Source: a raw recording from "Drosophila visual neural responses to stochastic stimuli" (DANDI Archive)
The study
The authors image neurons of the motion-detection circuit in the optic lobe of living Drosophila while the flies view visual stimuli. They alter ion channel expression in single cell types to ask how the timing of excitatory and inhibitory inputs sets the speed tuning of motion detection.

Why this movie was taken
It is one of many recordings in the collection, not chosen for what it shows, and may be uneventful. It is a control female with no manipulation listed (Tm3_GC6f), for comparison with flies whose Tm3 channels were altered. Tm3 neurons, excitatory medulla inputs to the direction-selective T4 cells, express GCaMP6f (brighter when calcium rises). One grey fluorescence panel; 195 frames, each the average of 4 raw frames, about 0.31 s apart, 0 to 59.69 s. The clip is raw frames 1897-2676 of 10105, so 0 s is not the start of the recording. Times assume 13 Hz (the series header says 3 Hz, taken as an error). The stimulus during the clip and the scale are not recorded. Averaging and 1 px smoothing blur fast changes. Contrast is fixed. Frames appear already motion-corrected, so jumps or black margins can occur; bleaching is uncorrected. Horizontal stripes or uniform flicker are probably stray stimulus light. The picture may be rotated or mirrored. No structures are labelled.

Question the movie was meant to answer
How does calcium in unmanipulated Tm3 neurons behave over time during a visual stimulation session, and where in the field does it change, if at all?

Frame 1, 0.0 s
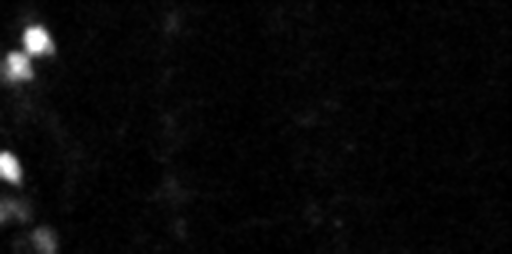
Tm3 neurons carry the ON (brightening) signal in the fly's motion pathway. From other work, each has a soma in the medulla cortex and a neurite that runs down through the medulla, arborising in the outer layers (M1 and M5) and again near layers M9-M10, where it releases acetylcholine onto T4 dendrites, before continuing to the lobula (PMC6845231, PMC5435463). Its main input, L1, is glutamatergic and inhibitory. When light hyperpolarises L1, glutamate onto Tm3 falls; the resulting depolarisation needs GABAergic as well as glutamatergic inhibition in the circuit (PMC6845231), and calcium then enters through voltage-gated channels. How fast Tm3 rises and falls relative to the other T4 inputs helps set which speeds T4 prefers, so these control cells give the normal time course.

At this moment the neurites give little signal. Five or so compact bright bodies at one edge are probably somata in the cortex; their brightness may reflect the large volume of indicator they hold as much as their calcium, and one frame cannot separate the two. Deeper in, a faint patchy band and a second, sparser one are probably the outer-medulla and deep arbors, sitting close to background. That fits terminals whose GCaMP6f is mostly calcium-free, though sparse expression or an off-plane arbor would look similar. The arbors are where a visual response should show best.

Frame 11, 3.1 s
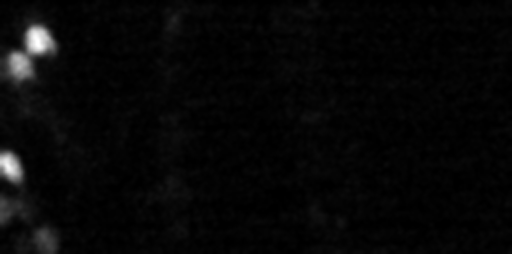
The Tm3 neurons give no sign of an ON response here; they look more like cells recovering from activity before the clip. Neither presumed arbor band brightens. The lower outer-band patch and a small deep punctum near it lose about a third of their faint signal within the first second or so and then only flicker. Without a stimulus record, this could mean that no effective brightening reached these cells' receptive fields during the interval.

The clearest change is a gradual dimming of the somata over the 3 s: by about a tenth in the uppermost cell, somewhat more in the lone cell below, and over a quarter in the second cell of the upper pair. Calcium may be falling slowly there; a soma has little membrane for its volume, so pumps would clear it more slowly than in a thin neurite, and the arbors do settle first. The bodies shift slightly in the first second, so a small change of focal plane or some bleaching could add to the loss. A real calcium decline should be able to reverse without the bodies moving.

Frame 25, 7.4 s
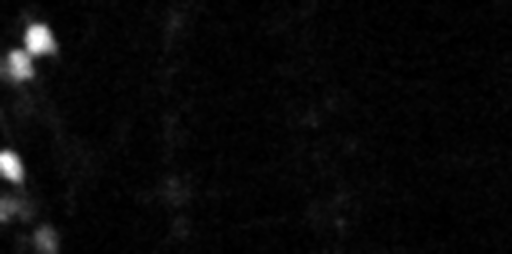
The Tm3 cells go through a shared calcium rise that begins near 5.5 s. The somata dim until 5.2-5.5 s and then climb steadily for about 2 s; by 7.4 s the uppermost cell has gained more than a third, its neighbour and the lone cell about half, and the small faint soma below the lone cell nearly doubles. This reversal rules out bleaching as the main cause of the earlier dimming. The tissue moves sideways by only a few hundredths of a soma's width, which favours calcium, although a shift in depth could also brighten the somata together.

The presumed arbors start at 5.5 s: the lower outer-band patch roughly doubles in one 0.3 s step, well beyond its usual flicker, while the deep punctum gains more gradually. The patch slips back by 6.2 s and begins to rise again at 7.4 s, whereas the somata keep climbing. That order would fit calcium entering thin neurites quickly while bulky somata fill more slowly. A broad light increment relieving L1 inhibition could recruit several columns together, though without the stimulus record that is a guess.

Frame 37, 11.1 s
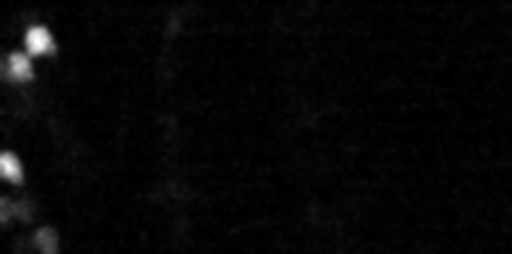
The Tm3 cells hold their shared calcium rise for several seconds before they begin to return to rest. The arbors peak a second time at 7.7 s, when the lower outer-band patches and the deep punctum reach nearly three times their quiet level. The outer patches are back near background by about 9.5 s. The punctum stays at nearly twice its quiet level until about 9.5 s and reaches background only at 10.8 s, so some terminals probably kept receiving weak drive for about 5 s.

The somata peak around 7.7-8.6 s, lose only a tenth or so by 10.5 s, and fall faster from 11.1 s, just after the punctum has emptied. A plateau followed by a fall is easier to explain by calcium entry that continues and then stops than by slow clearance from a brief pulse. Faint fibres running inward from the upper pair, probably cell-body fibres, show best at 8.0-8.6 s and weaken with everything else, which also suits a slow focal shift; a small sideways displacement at 9.2-9.8 s does not match the later fall.

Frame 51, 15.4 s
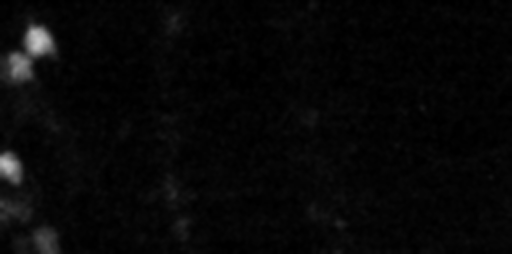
The Tm3 somata finish recovering early in this interval and then rest, until their presumed arbors start a new calcium rise. The upper pair and the lone cell lose about a fifth of their signal between 11.1 and 12.3 s, then change little until 15.4 s apart from a slight further sink, ending somewhat dimmer than before the earlier rise. The steep part of the fall therefore takes only a second or two once it begins, which needs no unusually slow clearance of calcium; the small extra loss may be bleaching or slow drift in depth.

The arbors stay near background until 15.1 s. At 15.4 s the lower outer-band patch and the deep punctum both double, far beyond their flicker in the quiet seconds before, while the upper pair and the lone cell are still at their floor. Gains at matching heights in both layers would fit renewed calcium entry into neurites of the same columns, and argue against a global change in light or gain. The arbors also rose sharply at 5.5 s, about 10 s earlier. If this is a response, the somata should follow.

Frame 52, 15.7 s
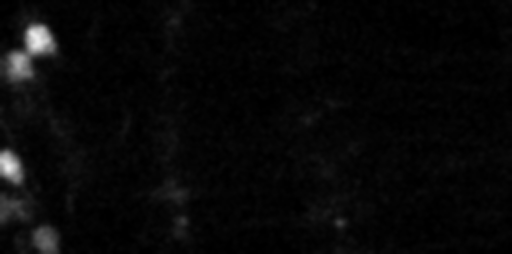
The Tm3 cells brighten together within this single 0.3 s step, as expected if the arbor rise at 15.4 s was the start of a second shared calcium rise. All the somata gain at once, by about a fifth in the uppermost cell's neighbour, more than a quarter in the uppermost cell and about two fifths in the lone and lowest cells, ending their rest. The deep punctum now stands at almost four times its quiet level and the lower outer-band patches at about twice theirs or more, while other deep spots change little. That uneven gain would fit calcium entering some terminals more than others, perhaps where a light increment has relieved L1 inhibition.

The arbors led the somata by one frame, the order expected if thin neurites fill first. The tissue shifts by only a few hundredths of a soma's width, and the outer-band patch farthest up does not brighten, so a general sharpening of focus is unlikely to explain the gain, although the thin cell-body fibres do become easier to trace. True calcium entry should persist and then decay, arbors first.

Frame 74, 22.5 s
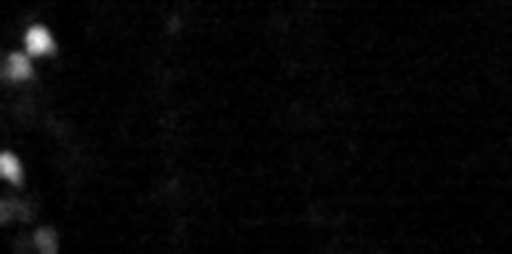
The Tm3 cells hold raised somatic calcium for about 6 s and then recover, passing the test set at 15.7 s. The uppermost and lone somata keep gaining unevenly to peaks near 20.0-20.3 s. The uppermost cell's neighbour climbs too, by about two fifths in all, somewhat less than they do. The somata stay high until 21.8 s and then drop by about a quarter within a second.

The strong arbor phase is much shorter. The deep punctum and lower outer patches lose more than half of their gain by 16.0 s. They do not stay quiet, however: the punctum averages nearly twice its resting level over the following seconds, with a brief rise at 17.8 s and another at 20.0-20.6 s, when the lower outer patch joins it. It falls to near background around 21.2-22.2 s, as the somata start down. A sharp onset followed by weak, fluctuating calcium entry, ending about 5 s later, would fit a stimulus that lasts that long. The tissue is displaced by about a twentieth of a soma's width at 20.0-20.6 s, so movement may add to that late gain, but the plateau persists outside those frames.

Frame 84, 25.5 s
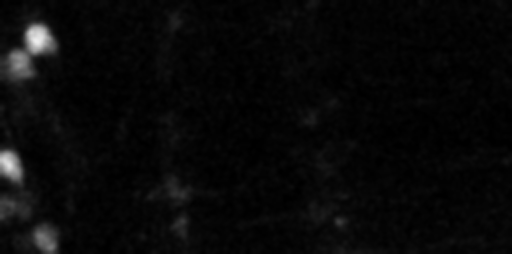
The Tm3 neurites show their clearest shared calcium rise so far, and it arrives abruptly. From 22.5 to 24.9 s both presumed arbor bands stay near background while the somata flicker and sink a little further. By 25.5 s two lower patches of the outer band, the familiar deep punctum and a second deep spot farther up all stand out, the punctum at about four times its quiet level, with a faint process running between the layers at the lower level. Gains in both layers along one neurite path fit depolarisation spreading through Tm3 cells and calcium entering their arbors, including the terminals that would drive T4.

Earlier arbor rises began near 5.5 and 15.4 s, so a spacing of about 10 s is emerging. A repeating stimulus could produce it, but three events do not firmly establish a period. The somata shift by about a twentieth of their width as the lone and lowest cells brighten, so a brain movement bringing neurites into focus remains possible. The uneven gain, several-fold in the lower arbors, small in the upper pair and absent in the outer-band patch farthest up, favours calcium.

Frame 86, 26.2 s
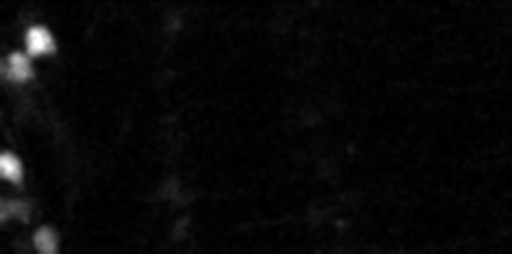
The first burst of calcium in the Tm3 arbors is already passing while the somata keep their gain, the order expected if calcium enters and leaves thin neurites faster than bulky cell bodies. Both presumed arbor layers peak at 25.8 s, when the deep punctum is about a quarter brighter than at 25.5 s. By 26.2 s the punctum, the lower outer patches and the second deep spot have weakened, the punctum by more than half. The uppermost and lone somata brighten by 25.8 s and give back only a little at 26.2 s. The uppermost cell's neighbour starts later but gains most of the three, rising by about half between 25.5 and 26.2 s.

This burst therefore lasted well under a second, compatible with a brief Tm3 depolarisation followed by GCaMP6f decay, and at least one soma was still filling as the arbors emptied. Opposite trends in arbors and soma are hard to explain by bleaching or a uniform light change. The tissue is displaced by about a twentieth of a soma's width at 25.5-25.8 s and back in place at 26.2 s, exactly as the arbors peak and fall, so a tilt through the focal plane could still contribute to this sequence.

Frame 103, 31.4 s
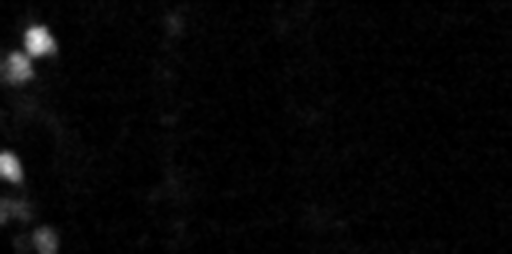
The Tm3 cells go through a second burst of calcium entry, hold a plateau and then recover. At 27.1 s the deep punctum brightens again almost to its first peak, the lower outer-band patches rise less, and the upper pair and lone cell reach their brightest. A small displacement accompanies this burst, so movement may add to it, but the unequal rebound suggests that some terminals received renewed input.

The lower patches are close to background by about 28 s. The punctum falls steeply too, but lingers at one and a half times its quiet level or more until about 30.2 s and reaches background near 30.8 s. The somata lose signal only slowly to 30.8 s, then drop by about a sixth to 31.4 s, their lowest level of the interval. Calcium in the neurites thus ends shortly before calcium in the somata, about 5 s after the onset at 25.5 s, as expected if weak drive continued for that long and then stopped. The somata hold position during the fall, so sideways motion cannot explain it, although the concurrent fading of the cell-body fibres keeps depth drift possible.

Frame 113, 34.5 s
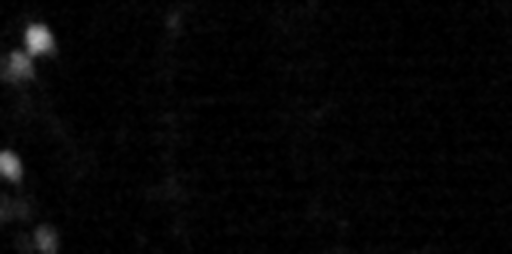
The Tm3 cells stay between events, with quiet arbors and somata that sink to a lower level than at 31.4 s, so that was not the bottom of the recovery. The uppermost soma and the lone cell hold or gain slightly until about 32.9 s. All the somata then dim to 34.5 s, the uppermost cell's neighbour and the lone cell most and the lowest cell least.

The presumed arbors show no coordinated rise: the outer patches and deep puncta flicker near background, so nothing here suggests renewed input to T4. After the steep loss around 31 s the somata fade only slowly, as residual calcium clears from bulky cell bodies. Part of the last step is probably not calcium: at 34.5 s the tissue is briefly displaced, by a few hundredths of a soma's width, the cell-body fibres are at their faintest, and every soma dips at once.

The tentative 10 s spacing predicts another arbor rise near 35-36 s; its absence would weaken the idea of a repeating stimulus.

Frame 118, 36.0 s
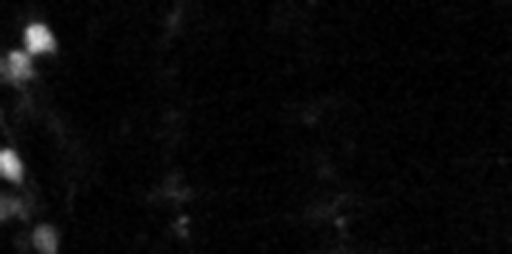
The Tm3 cells begin another abrupt, shared signal rise, at about the time the 10 s spacing predicted. Both presumed arbor layers stay near background through 35.7 s. By 36.0 s the lower outer-band patch, a pair of small spots below it and the familiar deep punctum stand out, the punctum at about four times its quiet level, with a weaker spot farther up the deep layer. Recruitment at matching levels in both layers fits calcium entering the arbors of the same columns. With earlier onsets near 5.5, 15.4 and 25.5 s, this makes a strong case for a repeating drive, probably a periodic stimulus releasing Tm3 from inhibition.

This time the arbors do not visibly lead: the uppermost cell and its neighbour gain about a third and the lone soma more than half in the same 0.3 s step. Somatic calcium should lag, and the cell-body fibres sharpen as the whole tissue shifts by about a twentieth of a soma's width, so a recurrent brain movement, perhaps itself stimulus-evoked, could contribute. Against that, the outer-band patch farthest up stays level. The arbors' persistence and decay will help separate the two.

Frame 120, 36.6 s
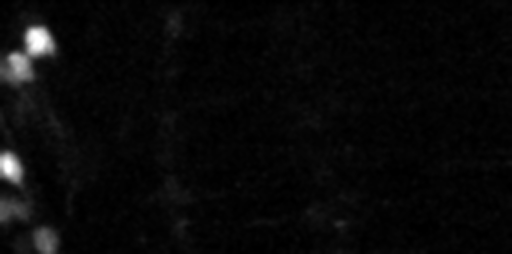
The Tm3 arbors are already losing signal while their cell bodies are still gaining or holding it, the same order as at 25.5-26.2 s. The outer-band patch and the spots below it weaken by 36.3 s. The deep punctum holds until then and loses about a third by 36.6 s, when the weaker spot farther up is also fading. The uppermost and lone somata brighten at 36.3 s and then level off, while the uppermost cell's neighbour is still climbing and has gained most, nearly two fifths since 36.0 s. A brief depolarisation would give this sequence if thin neurites clear calcium quickly and the bulky somata integrate it more slowly, so the somatic lag missing at 36.0 s now appears.

A thin process between the layers near the punctum's level, probably a Tm3 neurite, shows most clearly at 36.3 s. The tissue, displaced at 36.0-36.3 s, has moved back by 36.6 s while the somata stay bright, so that sideways shift is not what brightened them; a tilt affecting arbors and somata differently could still contribute. The previous event's arbors rebounded after a similar dip, so this fall may not be final.

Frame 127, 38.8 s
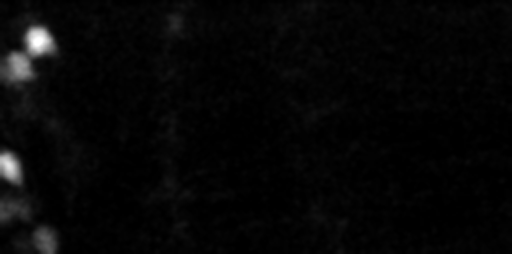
The Tm3 arbors quieten while the somata keep most of the rise that began at 36.0 s. The familiar deep punctum and lower outer-band patches sink through 36.9-37.5 s and are close to background by 38.2-38.8 s. The uppermost and lone somata, brightest around 36.3-36.9 s, drop by about a tenth at 37.2 s and then nearly hold, remaining well above their level before this event. Pumps and exchangers would empty thin arbors faster than bulky somata, although the arbors' weak signal also reaches noise sooner.

No rebound appears near 37.5 s, when the previous event's timing would have placed one. The dip and return at 25.5-27.1 s is therefore probably not a fixed part of the Tm3 response; variable input or a focal wobble could explain it. The step down at 37.2 s coincides with a small displacement of the tissue, so movement may account for part of it, but the somata stay raised once the tissue has returned. The outer-band patch farthest up keeps its faint signal, so the loss is local to the lower arbors.

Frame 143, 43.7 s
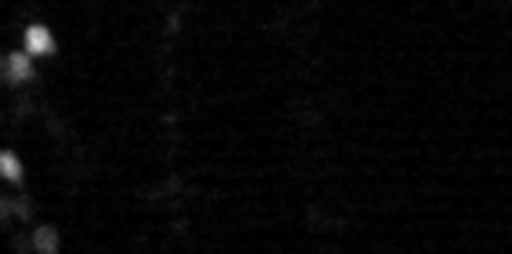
The Tm3 cells hold their plateau a little longer and then recover. The somata stay near plateau until about 40.3 s, some 4 s after onset, and then dim steadily to 43.7 s: the uppermost cell by about a fifth and the lone cell and the uppermost cell's neighbour by about a third. The familiar deep punctum does not go fully quiet before this fall. It flickers above background from 39.1 s, doubles briefly at 39.7 s with no clear partner in the outer band, and is at background by 40.9 s. Weak calcium entry at some terminals onto T4 therefore probably continued until about 5 s after onset, and the somata fell once it ended.

Apart from brief small shifts, the somata keep their positions and outlines, as they did when recovering from the 25.5 s event. A held plateau and a fall repeated after each abrupt rise fits an evoked calcium load better than one-way focal drift or bleaching. The fall is more gradual this time, so slow clearance from bulky somata or a gradual settling of the tissue may add to it; the weakening cell-body fibres fit either. The roughly 10 s spacing now predicts another rise near 46 s.

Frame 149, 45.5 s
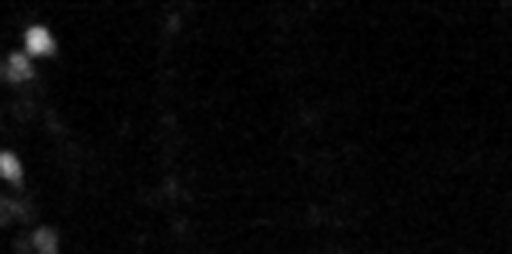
The Tm3 cells appear to have reached the floor between events, with little sign of drive in their arbors. The uppermost and lone somata lose little further signal from 43.7 to 45.5 s. A slight gain in the upper pair at 44.6 s is gone by 45.2 s and is no larger than the usual flicker, while the uppermost cell's neighbour ends marginally dimmer. This slowing of the decline is what calcium clearance would produce as the somata near resting levels, though a tissue plane that had finished settling would look the same. The faint cell-body fibre near the upper pair remains traceable, so nothing points to continued loss of focus.

Both presumed arbor layers stay near background, and the familiar deep punctum is not raised, so there is no evidence yet of renewed calcium entry at the terminals onto T4. Quiet arbors up to 45.5 s are compatible with the roughly 10 s spacing, whose test near 46 s is still to come.

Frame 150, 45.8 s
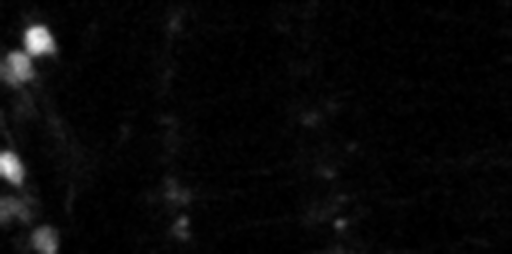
The Tm3 cells start another abrupt, shared signal rise, on the schedule the earlier events predicted. Onsets near 5.5, 15.4, 25.5, 36.0 and now 45.8 s are about 10.1 s apart, so a repeating drive, most likely a periodic stimulus that relieves Tm3 of inhibition, now looks much more probable than spontaneous activity or random drift. In one 0.3 s step the familiar deep punctum and the small pair of spots low in the outer band reach about four times their quiet level, joined by several weaker deep spots farther up, the widest recruitment so far. That suggests calcium entering arbors of several columns in both layers, including presumed terminals onto T4.

The somata brighten in the same step, with no resolvable lag behind the arbors: the uppermost cell gains nearly half, its neighbour and the lone cell about 70%, and the small faint soma below the lone cell doubles. Cell-body fibres appear beside the neighbour and above the lone cell, as expected if calcium also rises in them. This time the tissue does not shift sideways, and the outer-band patch farthest up barely changes, so the rise does not depend on displacement. A pure depth change cannot be excluded.

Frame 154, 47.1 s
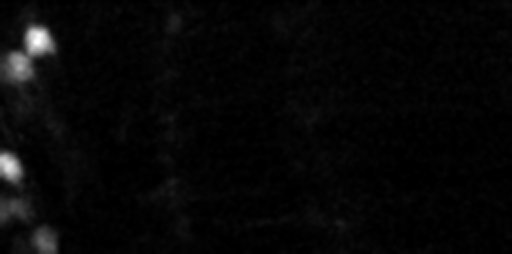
The Tm3 arbors lose most of their calcium signal within about a second while the somata keep their gain, the fifth rise to end its strong arbor phase in this order. The steepest loss comes in the first 0.3 s: by 46.2 s the deep spots farther up have faded and the outer-band pair has lost more than half of its gain. The deep punctum also drops at once, partly rebounds at 46.5 s, and nears background only at 47.1 s. A fall this fast suggests that the strongest calcium entry was over within one or two frames, so the peak drive onto T4 was probably transient, with some terminals receiving a little renewed input.

The uppermost and lone somata stay bright, losing only about a tenth by 47.1 s, and the uppermost cell's neighbour, which gained proportionally more than the uppermost cell, also holds. The tissue stays in place throughout. Arbors that empty while motionless somata remain bright favour calcium over a shared focal shift, though tilt could affect the two regions differently.

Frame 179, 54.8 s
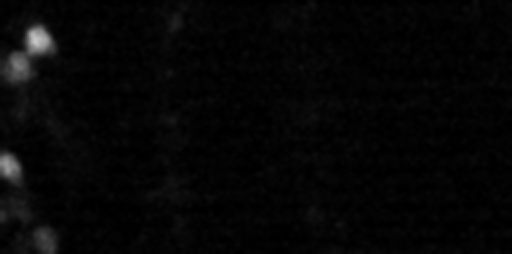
The Tm3 cells hold their fifth rise for several seconds and then let it go. The somata fluctuate around a plateau, with a slight sag at 48.6 s and a second high at 50.5 s, until about 52.0 s. All then fall by more than a tenth between 52.0 and 52.3 s, rest at a lower level, and reach their lowest point of this interval at 54.8 s.

Slow clearance does not by itself give such a plateau, because a pulse of calcium should fall fastest just after its peak. Weak continuing depolarisation probably keeps supplying the cells and then ends, perhaps with the stimulus, and the arbors support this: the deep punctum returns to about twice its quiet level from 48.0 s, stays there with small dips until 50.5 s, and is near background from 51 s apart from one flicker, before the somata fall. The lower outer patch rises only slightly. Drive onto T4 may therefore be strong at onset and weak but maintained for about 5 s. A stimulus-locked depth shift that holds and relaxes would also give a plateau, but the tissue is displaced only briefly, near 49.5 s. The next rise is due near 56 s.

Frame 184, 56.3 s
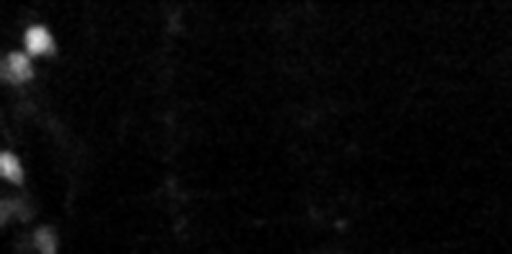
The Tm3 cells appear to be starting a sixth shared calcium rise, on schedule. The arbors stay near background through 55.7 s. The familiar deep punctum is then barely raised at 56.0 s and more than doubled by 56.3 s, with only a slight gain in the lower outer-band patches. An onset near 56 s extends the series of roughly 10 s intervals, so a repeating stimulus that relieves Tm3 of inhibition remains the best explanation, with movement locked to it as the main rival.

So far fewer arbors are recruited than at 45.8 s, and the punctum reaches less than half of its level then. The averaged frame may have caught only the start of the response, or fewer terminals onto T4 may be responding this time. The somata edge up at 56.0 s and brighten further at 56.3 s, by about a sixth in the uppermost cell and more than a quarter in its neighbour and the lone cell relative to 55.7 s. The tissue does not shift sideways, which favours calcium entry. The cell-body fibre below the pair is slightly clearer, however, so a small focal change could still add to the gain.

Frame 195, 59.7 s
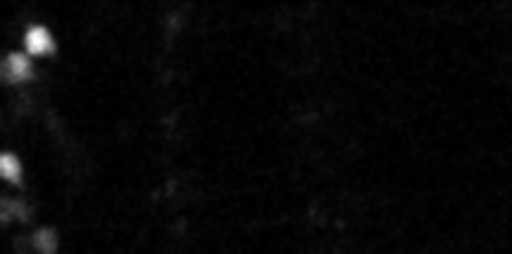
The Tm3 cells pass the peak of their sixth shared rise and hold a raised signal as the clip ends. The deep punctum falls from its small peak by 57.2 s but then stays at one and a half times its quiet level or more to 59.7 s, touching twice that level at 59.4 s. The recruitment of arbors is spread out in time: at 58.2 s the deep spot farther up nearly doubles, and another deep spot beside that level brightens from 58.2 to 58.8 s, about 2 s after onset. Different presumed terminals onto T4 may thus be driven at different moments, as a moving or changing stimulus could do, instead of all together as at 45.8 s.

The uppermost soma gains until about 57.8 s and stays bright to 59.7 s. The lone cell peaks near 57.8-58.2 s and then slips, and the uppermost cell's neighbour climbs and holds with them. This repeats the plateau after 45.8 s and suggests weak continuing calcium entry. The somata barely move, though a held depth shift remains possible. The unmanipulated Tm3 cells thus show small, recurring rises about 10 s apart, sharp at onset in the arbors and held for several seconds in the somata, probably stimulus-driven.

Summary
Tm3 neurons convey brightening to T4: light hyperpolarises glutamatergic L1, and Tm3 depolarises through a circuit that also needs GABAergic inhibition (PMC6845231); calcium entry at its deep terminals then promotes acetylcholine release. These steps are known from other work; the movie reports only GCaMP6f signal. Six shared rises began near 5.5, 15.4, 25.5, 36.0, 45.8 and 56.0 s, a regular cycle of about 10.1 s. At most onsets the same deep punctum and the lower outer-band patches rose two- to fourfold and lost most of that within about a second; the first and last onsets were weaker. The punctum then stayed at roughly twice its quiet level and emptied about 5 s after onset. The somata rose by about 15-60%, held a plateau for 5-6 s, and fell mostly over the next 1-3 s. The outer-band patch farthest up did not take part in the onsets. Three other control flies of this dataset show the same 10.1 s cycle, with arbors raised for about 5 s of it, so a periodic stimulus, about 5 s on and 5 s off, is the likely cause.

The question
The movie answers most of it. Unmanipulated Tm3 cells showed small rises 10.1 s apart (if 13 Hz is right): a sharp peak and a weak plateau in the arbors, a prolonged plateau in the somata. Change was concentrated in the lower outer-band patches, the deep punctum and all five somata; most of both layers changed little. The onsets at 15.7, 25.5, 36.0 and 45.8 s against quiet arbors at 34.5 and 45.5 s show this best. Small displacements, about a twentieth of a soma's width, occur mainly in the raised half of the cycle, including at 25.5 and 36.0 s. The widest rise, at 45.8 s, had none, and no region dimmed as others brightened, so movement is unlikely to be the main cause, though a depth change is not excluded. Without a stimulus record the rises cannot be tied to a particular stimulus, and the averaging blurs the fast kinetics relevant to T4 speed tuning.

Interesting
1. The arbor signal has two phases, a peak under a second long and then a weak plateau that ends about 5 s after onset, just before the somata fall. In other work Tm3 responds to a 5 s full-field ON flash with a transient (PMC6845231), so the plateau may reflect stimulus content that keeps changing, or weak maintained input. High confidence in the pattern, moderate in the cause. Aligning the trace to logged stimulus times, with a calcium-insensitive red marker, would test it.

2. One deep punctum takes part in every rise, while other deep spots join only sometimes: most widely at 45.8 s, and about 2 s late at 58.2 s. Terminals may differ in receptive field and so meet a moving stimulus at different times, or simply differ in expression and focus. High confidence in the recurrence, low in the explanation. Local flashes mapping each terminal's receptive field would test it.

3. The somata gain unequally. The brightest, uppermost cell gains proportionally least or nearly so, its neighbour usually gains more, and the faint soma below the lone cell gains about 50-90%. Tm3 cells may differ in input or calcium handling, but out-of-focus light and resting indicator level also set the ratio. Moderate confidence in the difference, low in the cause. Volumetric imaging with each soma traced to its arbor would test it.

